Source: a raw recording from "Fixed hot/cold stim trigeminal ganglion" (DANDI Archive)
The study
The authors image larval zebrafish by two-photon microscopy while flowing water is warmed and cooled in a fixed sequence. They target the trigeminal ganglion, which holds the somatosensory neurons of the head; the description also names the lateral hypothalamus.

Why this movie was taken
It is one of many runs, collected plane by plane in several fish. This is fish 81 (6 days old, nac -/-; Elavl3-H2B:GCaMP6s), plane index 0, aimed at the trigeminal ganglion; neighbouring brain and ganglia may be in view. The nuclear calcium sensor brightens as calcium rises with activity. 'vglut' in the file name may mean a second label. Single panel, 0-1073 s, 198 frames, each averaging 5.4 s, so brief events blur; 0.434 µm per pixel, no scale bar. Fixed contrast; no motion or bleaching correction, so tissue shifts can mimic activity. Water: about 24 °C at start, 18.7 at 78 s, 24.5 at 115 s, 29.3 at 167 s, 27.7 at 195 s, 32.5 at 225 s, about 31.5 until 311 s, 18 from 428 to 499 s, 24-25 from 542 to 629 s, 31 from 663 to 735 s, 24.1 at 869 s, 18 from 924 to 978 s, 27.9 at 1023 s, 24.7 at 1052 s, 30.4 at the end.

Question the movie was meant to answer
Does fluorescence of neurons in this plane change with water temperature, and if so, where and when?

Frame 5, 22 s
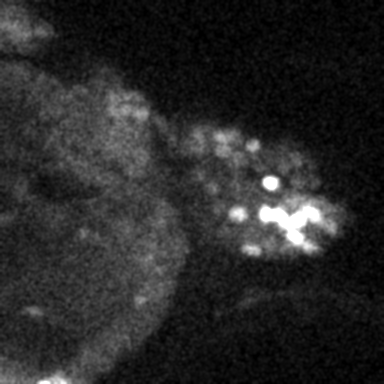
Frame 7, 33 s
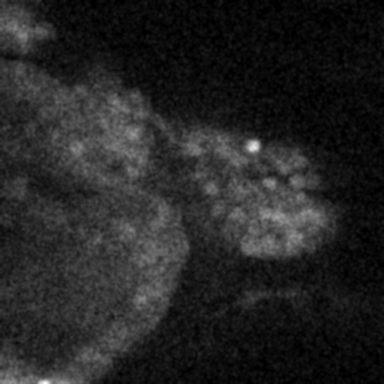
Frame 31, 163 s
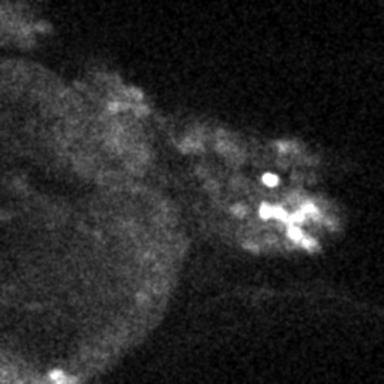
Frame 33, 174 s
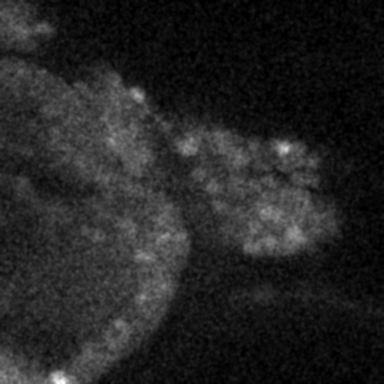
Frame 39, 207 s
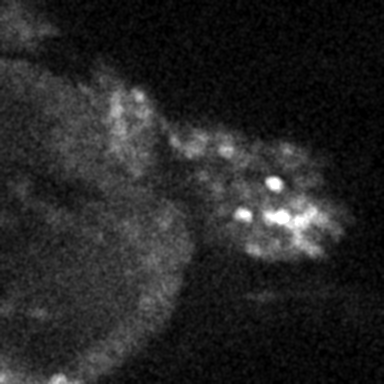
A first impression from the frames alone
The two functional classes sit on opposite sides of an anatomical cleft. Seen: a dark gap separates a row of nuclei along the upper edge from the larger outer lobe (clear at 87, 120, 577 and 763 s). Slow warmth, cooling and cold responses come from the upper row; the burst cluster and its separate companion lie below the gap. Established: the anterior lateral line ganglion lies beside the trigeminal ganglion. Inference: the bursting mass may be another ganglion or a mechanosensory subdivision, with thermosensory trigeminal cells confined to the row. That would explain bursts poorly locked to temperature.

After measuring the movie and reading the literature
Slow and bursting nerve cells form separate patches
In two of three baby zebrafish, strongly slow-changing sensory cells lay mostly along one edge of a head nerve-cell cluster and cells that flashed together lay in a lobe across a thin dark gap, but the recordings cannot say whether the gap is the true border or divides two ganglia.

Larval fish sense water temperature on the head through trigeminal neurons, which lie beside ganglia serving other senses. The first reader proposed that two kinds of activity sit on opposite sides of a gap, and that the gap may divide two ganglia.

What failed comes first. A border exactly at the gap is not established: straight splits at other angles often do as well, and only one of five recordings passes at 5%. Slow, temperature-fitting cells are not confined to the row; at a looser threshold they number 30 of 55 above and 32 of 103 below, and one plane reverses. Burst cells were chosen by resemblance to the lobe, which partly builds in the result. Ganglion identity cannot be tested: there is no marker and no orientation.

What survives is a separation into patches. The gap is real, roughly half as bright as tissue beside it. Over five recordings of two fish, burst-only cells were 0 of 55 above and 33 of 103 below; strongly slow cells were 29 of 55 above and 6 of 103 below. Slow amplitude, which uses no lobe reference, is higher above in all five. Fish 80 shows it best by eye: an upper body glowing slowly in the cold, a lower one flashing as a group. Plane 3 of fish 81 is weak and fish 97 shows no clear gap.

Could the processing make this? Averaging over 5.4 s hides firing order, so 'together' means within a frame. Clipped pixels in burst frames (up to 1,023) limit amplitudes, not positions. A plane has depth, so cells may mix. None would sort slow from brief cells by side, and brain, skin and gap stay flat during bursts.

The reader's 'poorly locked to temperature' is wrong for fish 81: 45 of 52 burst peaks over four runs fell above 27 °C. It is not overturned in fish 80 (6 of 11) or fish 97 (10 of 12), where the test is not significant. Bursts go with larger tissue steps in two of six recordings, so movement is only a candidate cause.

A lateral line lobe is anatomically plausible (PMC11844535). Strong spontaneous trigeminal peaks (PMC10423815) and strands between the bodies in fish 80 (inference) lean towards trigeminal. I put both patches trigeminal at about 40% and a lateral line lobe at 30%. The nearest study, PMC10423815, tested touch, not temperature, and saw no segregation of its touch types. The record has no analysis. A trigeminal or lateral line marker would settle it.

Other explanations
1. The lobe is the anterior lateral line ganglion and the row is trigeminal (about 30%). For: a gap, a compact round body, and PMC11844535, where the anterodorsal ganglion is spherical and directly adjacent and posterior to the trigeminal at 36-48 hpf. Against: the supporting argument of poor temperature locking fails in fish 81 (45 of 52 peaks warm), though not in fish 80; strands between the bodies. Which side is posterior could not be fixed.
2. The row is the other ganglion and the lobe trigeminal (about 10%). Same missing orientation. Against: slow temperature tuning is expected of trigeminal cells.
3. Chance patchiness that happens to lie across a gap (about 15%). For: arbitrary splits do as well in 4 of 5 recordings at the 5% level, and the burst reference is taken from the lobe. Against: same sidedness in fish 80 and 81.
4. Motion, focus or averaging artefact (under 5%). Against: nucleus-specific brightening with flat brain, skin and gap. Slow drift could still inflate the count of weak slow cells, especially below the gap and in plane 3.

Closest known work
Nearest: PMC10423815 (opened, passages and sections 3.2-3.5). Same: calcium imaging comparing larval zebrafish trigeminal and anterior lateral line neurons; strong spontaneous trigeminal peaks. Differs: touch, sound and flow, no temperature; two trigeminal touch subtypes with no anatomical segregation.
PMC11844535 (opened, passages): a spherical anterodorsal lateral line ganglion adjacent and posterior to the trigeminal. Anatomy only.
PMC5868122 (opened, passages): lateral line ganglion next to the trigeminal; no temperature responses in the passages read.
Left as new: a spatial separation of strongly slow cells from co-active bursting cells during temperature changes, in 2 of 3 fish, with ganglion identity unknown.

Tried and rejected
Unsupervised trace clustering: drift and noise clusters muddied the classes. Fast amplitude alone as class marker: failed in fish 81. Temperature-fit R2 as class marker: failed in planes 2 and 3 (AUC 0.55 and 0.32); slow drift also fits temperature and no per-cell shift test was run. Fish 80's pixel map was spoiled by an early shift; first 30 frames were dropped for ROIs. Movement as general cause of bursts: supported in 2 of 6 recordings. Rate of warming as general trigger: significant only in plane 0. Orientation from eye or ear outline: not possible.

